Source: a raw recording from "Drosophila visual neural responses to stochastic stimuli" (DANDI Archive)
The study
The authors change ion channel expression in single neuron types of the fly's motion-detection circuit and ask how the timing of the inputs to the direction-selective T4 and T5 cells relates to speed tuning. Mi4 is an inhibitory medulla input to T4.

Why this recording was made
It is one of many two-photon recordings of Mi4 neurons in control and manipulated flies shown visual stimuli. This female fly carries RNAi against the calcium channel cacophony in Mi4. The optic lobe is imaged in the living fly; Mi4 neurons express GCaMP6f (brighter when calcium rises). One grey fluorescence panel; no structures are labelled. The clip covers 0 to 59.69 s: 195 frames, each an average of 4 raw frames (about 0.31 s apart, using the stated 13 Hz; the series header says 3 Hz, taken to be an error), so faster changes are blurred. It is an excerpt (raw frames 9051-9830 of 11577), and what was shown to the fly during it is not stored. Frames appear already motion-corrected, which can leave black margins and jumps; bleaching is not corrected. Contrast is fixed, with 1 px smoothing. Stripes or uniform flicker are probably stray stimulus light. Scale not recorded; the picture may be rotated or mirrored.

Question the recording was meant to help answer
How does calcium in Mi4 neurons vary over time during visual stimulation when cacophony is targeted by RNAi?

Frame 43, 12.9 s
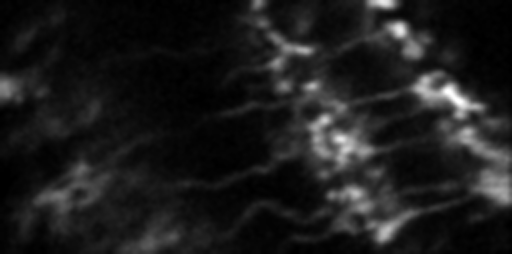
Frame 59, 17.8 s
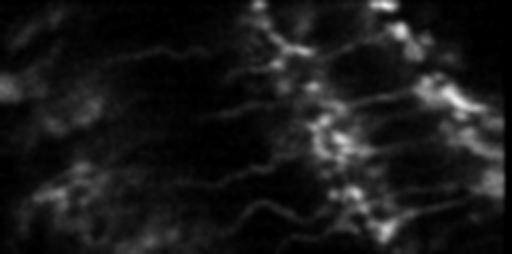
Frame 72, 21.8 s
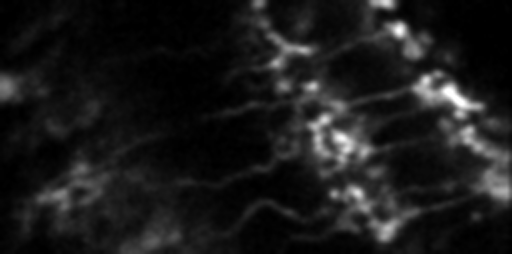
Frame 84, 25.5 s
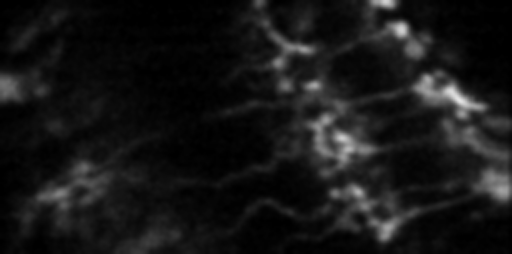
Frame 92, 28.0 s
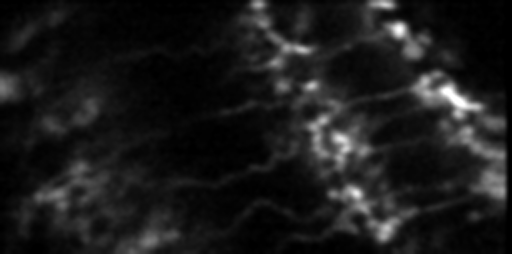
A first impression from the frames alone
Shared Mi4 signal cycle of about ten seconds with uneven spacing. Frames: terminals across columns and two layers reach shared lows near 8, 19, 27, 39, 49 and 58.5 s, each followed by recovery. The gaps are about 11, 8, 12, 10 and 9.5 s, so this is not a strict clock. Established: Mi4 gives slow, graded responses to brightening. Inference: my summary noted that another knockdown fly moved in step and a control fly had similar spacing. A fixed sequence of unequal light epochs therefore fits better than an internal oscillator, but the background does not say what drives the cycle and movement has a similar spacing.

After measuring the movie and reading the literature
Fly neurons follow a ten-second flicker-and-steady light schedule
In two flies recorded at the same point of the experiment, these visual neurons brightened and dimmed together with a light schedule of about five seconds of irregular flicker and about five seconds of steady light, which can be read from stray light in the dark parts of the picture.

What could not be tested comes first: no stimulus log, darkness control or inert marker exists here, and the paper could not be opened.

The observation holds. Mi4 varicosities rise and fall together (27 spots, median pairwise r 0.62), and all six reported lows are found, with three further lows. As a rhythm judged by itself it is marginal: p 0.037 in bright pixels, 0.28 in mid-brightness ones.

The driver can be read from stray light in the dark background. It alternates between regular row stripes and irregular whole-frame jumps. A flicker/steady wave near 10 s exceeds a matched null in 6 of 6 movies, weakest in rec_15983326 (p 0.012). With the bright signal regressed out, background jitter is 2.0 to 2.8 times larger in the flicker half, and bright structures show no such increase.

Rec_15982866, another knockdown fly over the same raw frames, had the same light sequence: background r 0.55 at exactly one frame of lag, surrogates at most 0.30. Regressing out bright pixels leaves 0.56; regressing out mid pixels too leaves 0.11, probably because those pixels contain the stray light.

Using the schedule read from the other animal, calcium is higher in flicker in 6 of 6 cycles and 25 of 27 spots in the main fly (+10.9%), and 5 of 5 cycles and 31 of 32 spots in the sibling (+13.4%). Stray light changes by 0.36% and 0.63% of bright fluorescence, so it cannot be the signal. Averaging could not create the cycle by aliasing (2-4% gain).

The first reader's stimulus idea is supported for these two flies, but unequal epochs are not: all six lows lie late in the steady half of a regular cycle, and timing scatter accounts for most of the uneven gaps. Much stays unexplained: the mean cycle takes up 37% of the main fly's variance, some dips are off schedule, and fast luminance does not predict its calcium.

The response sign does not generalise. Two controls are lower in flicker, one control and one knockdown are unclear. The two opposite flies have a different recording length and few cells, so this says nothing about genotype. The control's similar spacing is real, but in opposite phase.

The nearest paper opened, PMC8371135, alternates stimuli with grey in related neurons. This is an ordinary stimulus-locked response; what is useful is that stray light restores the missing stimulus timing. The cause within Mi4 is untested.

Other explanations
- Unequal light epochs (first reader): about 0.05. A regular wave, duty about 0.55, fits the stray light; gaps (SD 1.5 s) are only slightly wider than jitter in the minimum would give (1.1 s).
- Internal oscillator or state as main cause in these two flies: about 0.03. Calcium follows a schedule read from another animal, 6/6 and 5/5 cycles. It may contribute to the unexplained variance.
- Movement or focus as main cause: about 0.04. Median 15% of spot variance; stimulus-driven z-motion cannot be excluded without a marker.
- Stray light adding to the signal: about 0.01; 0.36% (main) and 0.63% (sibling) of bright F against 12.5-13.7%.
- Effect of cacophony RNAi: untested. Only 3 knockdown and 3 control flies, mixed signs in both.

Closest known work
- PMC8371135 (opened, passages), the nearest: two-photon GCaMP6f of fly visual interneurons, stimuli alternating with grey (gratings 4 s, grey 4 s; ternary noise preceded by 3 s grey). Same: stimulus/grey alternation and calcium responses to it. Differs: mostly OFF-pathway cells (Tm9, Tm4, CT1), Mi4 only discussed. Left as new: only the recovery of this recording's schedule from stray light, and Mi4's slow rise in two flies.
- PMC13211874 (opened, passages): feedback neurons C2/C3; L5 as main Mi4 input. No Mi4 calcium during flicker in the passages read.
- PMC7515906 (not opened): setup for imaging with projected stimuli and bandpass filters.
- Temporal contrast adaptation work in medulla inputs is recalled only; a check did not find it.

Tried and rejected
- Periodicity alone: marginal (p 0.037; 0.28 in mid pixels).
- Zero-lag match with rec_15983375 (r 0.46): different raw frames and opposite stray-light phase, so a coincidence of clip start. Similar spacing in a control is not evidence of a shared sequence.
- Fast luminance-to-calcium: none in the main fly; 0.42 at zero lag in rec_15982866, possibly direct stray light. Not used.
- Stripe amplitude as marker: weak in dim controls.
- Circular-shift p values for calcium (0.01-0.27) are coarse; main fly 0.041 unlagged.
- First permutation null searched a coarser grid than the fit; repeated with a matched search.
- Joint regression on bright and mid pixels lowers the two-fly background match to 0.11; bright only leaves 0.56.
- Processing: 4-frame averaging passes only 2-4% of signals that could alias to 10 s. Projection none; one plane. The excerpt gives only 5-6 cycles. Motion correction and the fixed display floor cannot make two flies share a frame-exact sequence. All seconds rest on 13 Hz; the stripe spacing implies about 179 Hz at that rate, plausible for a 180 Hz projector (inference).

